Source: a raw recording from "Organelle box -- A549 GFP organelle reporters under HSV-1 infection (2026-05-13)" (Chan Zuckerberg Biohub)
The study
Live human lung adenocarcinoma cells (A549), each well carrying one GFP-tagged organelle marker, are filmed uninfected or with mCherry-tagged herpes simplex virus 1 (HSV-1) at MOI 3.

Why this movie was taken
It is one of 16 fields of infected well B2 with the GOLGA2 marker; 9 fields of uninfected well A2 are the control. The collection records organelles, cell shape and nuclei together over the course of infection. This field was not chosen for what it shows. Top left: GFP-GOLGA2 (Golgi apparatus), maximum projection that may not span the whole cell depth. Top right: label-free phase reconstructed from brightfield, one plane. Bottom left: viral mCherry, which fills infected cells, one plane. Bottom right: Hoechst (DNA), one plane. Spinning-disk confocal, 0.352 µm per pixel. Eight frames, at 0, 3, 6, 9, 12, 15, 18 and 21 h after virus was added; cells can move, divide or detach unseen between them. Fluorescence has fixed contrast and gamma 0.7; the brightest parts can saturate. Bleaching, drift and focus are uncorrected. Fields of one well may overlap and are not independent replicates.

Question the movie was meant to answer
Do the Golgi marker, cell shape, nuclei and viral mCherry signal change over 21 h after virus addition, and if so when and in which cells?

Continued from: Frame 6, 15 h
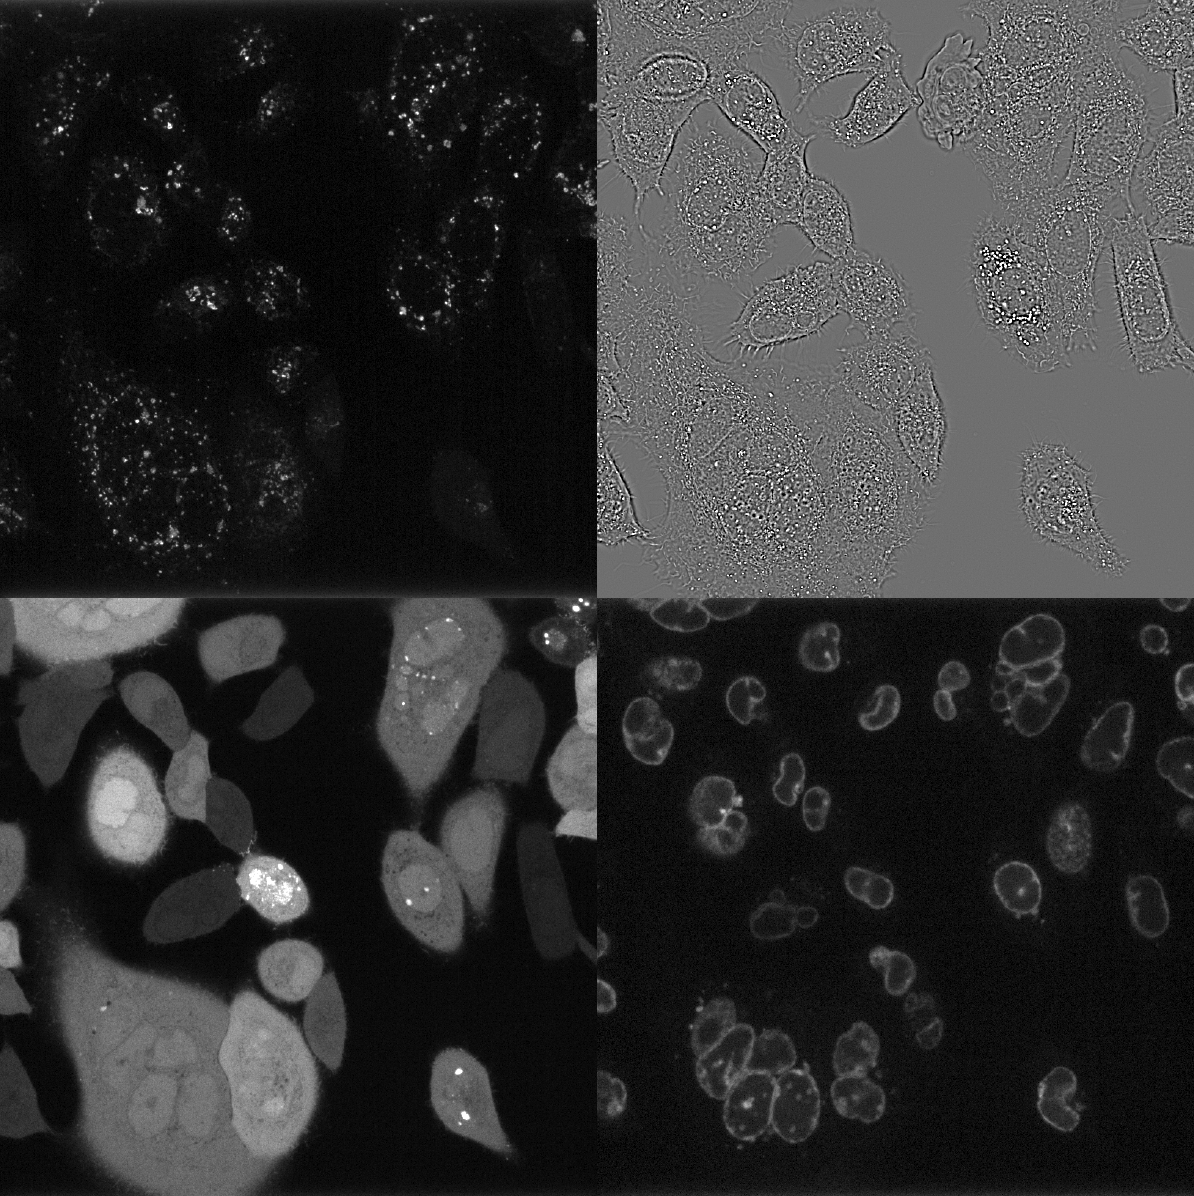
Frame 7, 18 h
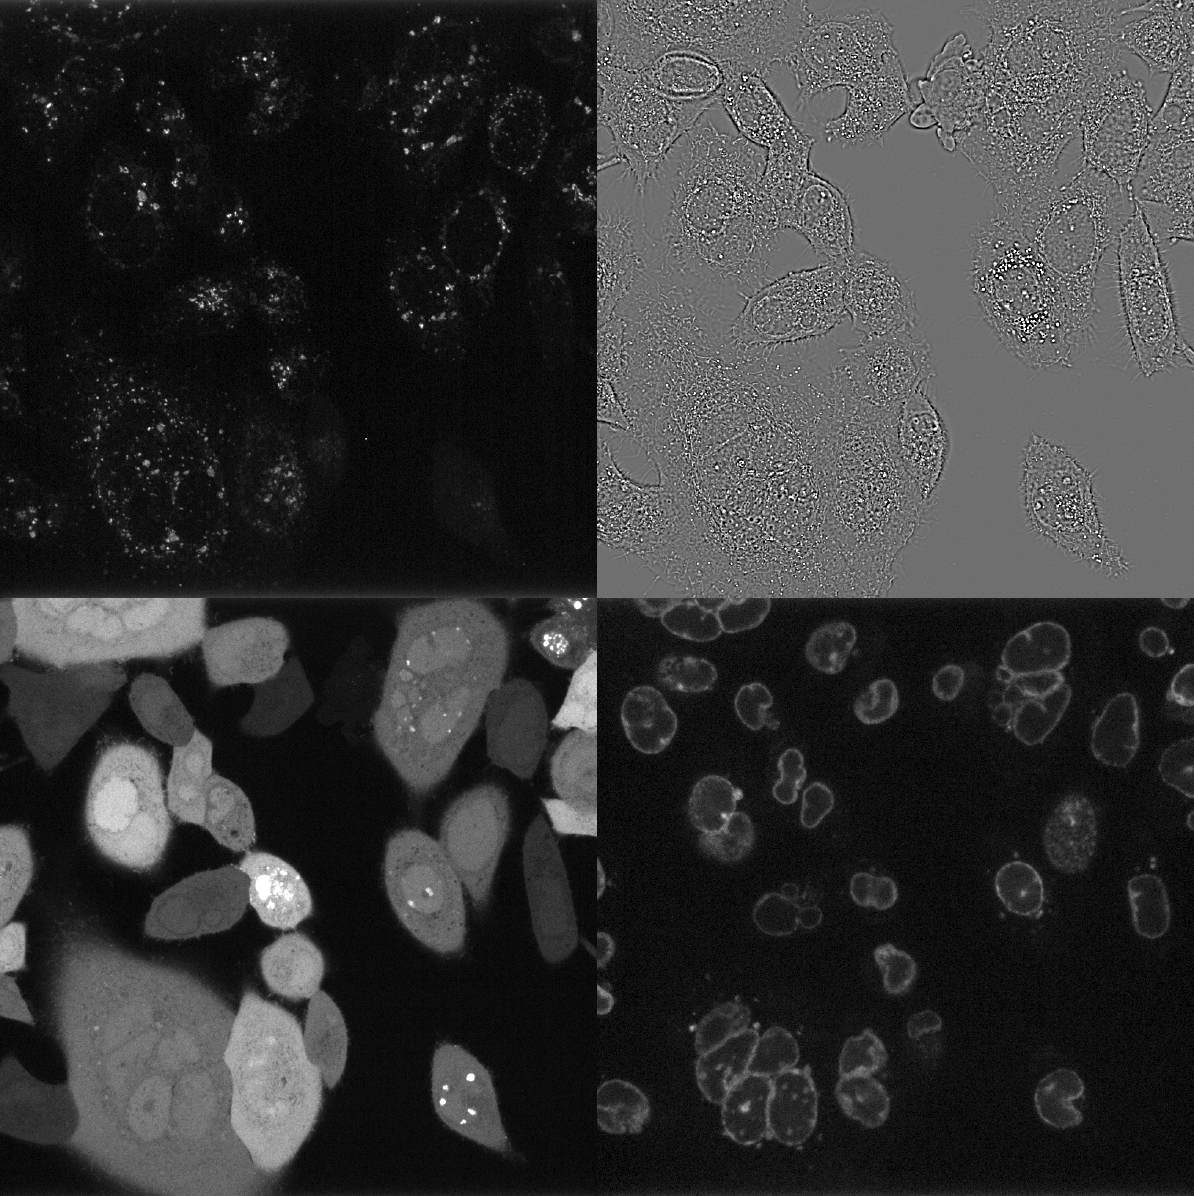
Infection is now filling in rather than spreading to new territory, with late-starting cells catching up. The upper holdout touching the central cell has brightened nearly fourfold, and mCherry now outlines a patchy nucleus and small dark vacuoles, while the other two holdouts have roughly doubled or more but remain much dimmer. Even the blebbing cell now shows clear though faint mCherry, so its early retraction preceded detectable reporter.

Viral product is also concentrating locally. The isolated cell has gone from two obvious spots to several, and the central cell's clumps have partly merged into a larger mass, fitting assembly sites or aggregates.

Golgi dispersal continues: the formerly compact holdout's clumps have become finer puncta, and GOLGA2 now rings the nuclei of two right-hand cells. One, beside the granular cell, keeps mottled chromatin without a clear rim, so dispersal need not wait for obvious chromatin margination. The brightest GOLGA2 signal has lost about half its starting intensity, against 10–15% in uninfected fields. Spreading into small puncta probably accounts for much of this, though bleaching and focus may contribute.

The large syncytium has stopped brightening while its neighbour continues to rise across a sharp boundary, further evidence against fusion there.

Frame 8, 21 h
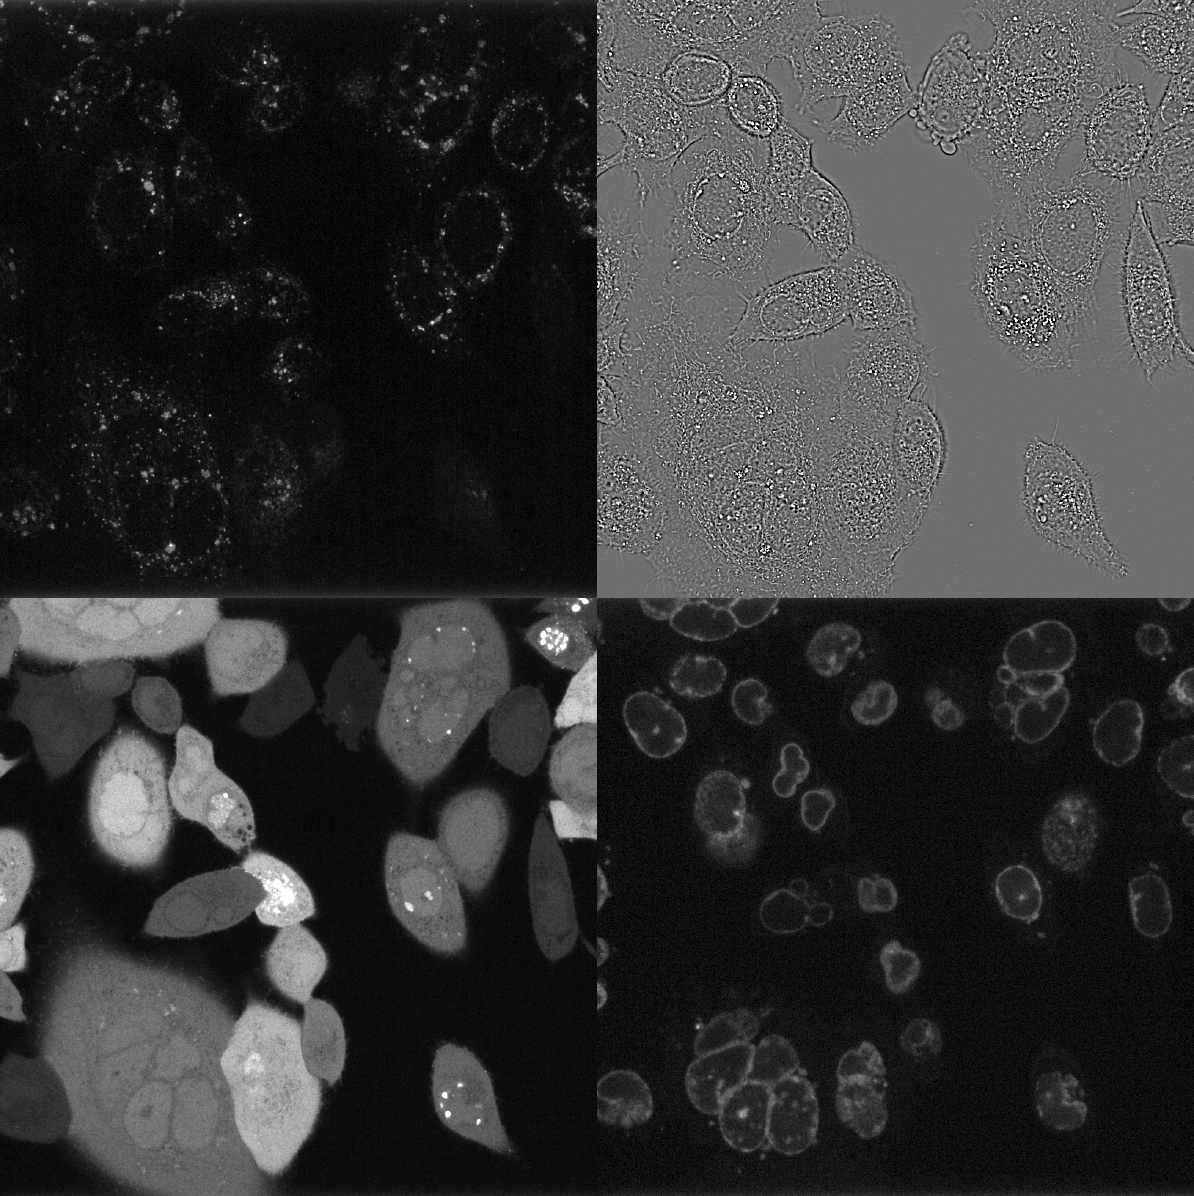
Late in infection, cell fusion and local concentration of viral product continue without obvious lysis. The vacuole-bearing upper holdout and the cell above it, with a lobed nucleus, differed across an edge in mCherry at 18 h; now their signals are close and no sharp boundary is visible, although the two cells' nuclei stay separate. Mixed cytoplasm after fusion best explains this, although converging expression is possible. Dense mCherry spots now cluster over the holdout's nucleus. In the large syncytium's two-nucleus neighbour, smaller bright areas over the nuclei have given way to a denser patch over one, and the chromatin has become patchier. These are probably assembly sites or aggregates.

Contact alone does not ensure fusion: the dim holdout still abuts the brightest central cell across a sharp edge. Its GOLGA2 has spread further along the cell, continuing its delayed Golgi dispersal.

The blebbing cell's mCherry has about doubled, confirming late expression. In the left fusion body, one nucleus has blurred, through either structural loss or movement out of focus, and the isolated cell's deeply notched nucleus has lost part of its smooth DNA rim. Most cells remain attached, so infection has remodelled this sheet more than destroyed it by 21 h.

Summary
In A549 cells, a cis-Golgi ribbon beside the nucleus processes and sorts cargo. HSV-1 is known to replicate in the nucleus, use Golgi- and endosome-derived membranes for envelopment and put fusion proteins on the cell surface. At 0 h most cells are flat, with compact GOLGA2 and no detectable mCherry. At 3 h Golgi scattering appears mainly in a probably mitotic cell, whose division seems to fail by 6 h.

By 6 h mCherry faintly fills a subset, some nuclei show rims of DNA around dark interiors (probably expanding replication compartments), and many cells retract. By 9–12 h most cells express mCherry, GOLGA2 breaks into puncta, and neighbours probably fuse into multinucleate bodies, the largest with five nuclei. At 15 h late-starting cells turn on and the compact-Golgi holdout loosens its ribbon; through 21 h viral product concentrates into spots and another pair apparently fuses. Most cells remain attached at 21 h, so remodelling outweighs visible loss, though unseen detachment is possible.

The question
All four readouts change. mCherry is undetectable at 0 and 3 h, faint in a subset at 6 h and widespread by 9–12 h, with holdouts visible at 15 h and the blebbing cell from 18 h. GOLGA2 disperses in the granular cell by 6 h and in most cells by 12 h; fragmentation at 8–12 h is reported at similar doses (PMC7948757). The holdout, compact at 12 h, loosens at 15 h and is finer by 21 h. Chromatin rims appear from 6 h and are common by 9 h. Retraction peaks around 6 h, then respreading and fusion dominate.

Three uninfected fields examined show no mCherry, keep mostly compact GOLGA2, stay spread and grow denser, and have few nuclei with rims, so the changes go with infection. Two other infected fields show the same sequence. The answer is clear for timing and differences between cells. It remains partial for mechanism: the comparison is one well against one well, some shape and Golgi changes precede clear mCherry, and notched nuclei occur without infection. GOLGA2's brightest signal fades more than in controls, but dispersal, bleaching and focus cannot be separated.

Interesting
1. Fusion looks selective. The large syncytium stays distinct from its two-nucleus neighbour, by a thin gap at 9–12 h and a sharp mCherry step at 15–21 h, when the neighbour becomes about twice as bright; other pairs apparently merge. The neighbour may itself have come from a fusion. Surface glycoprotein levels or junctions might decide. I am fairly confident of the boundary, not of its cause. Membrane labelling, photobleaching across contacts and sequencing viral gB, gK and UL20 would test this.

2. mCherry forms different patterns of spots: few and large over the isolated cell's nucleus from 6 h, dense clumps in the central cell, and small spots lining nuclei in the upper syncytium. These may be assembly sites or aggregates. The patterns are clear, their identity uncertain. Z-stacks with capsid and ICP8 staining, plus correlative electron microscopy, would help.

3. Some cells retract at 6 h before detectable mCherry, and several later respread. Uninfected fields imaged on the same schedule do not retract, which argues against imaging stress alone. Early viral proteins, entry signalling or something in the inoculum could be responsible; confidence in which is low. UV-inactivated virus, mock inoculum and an immediate-early reporter would separate these.

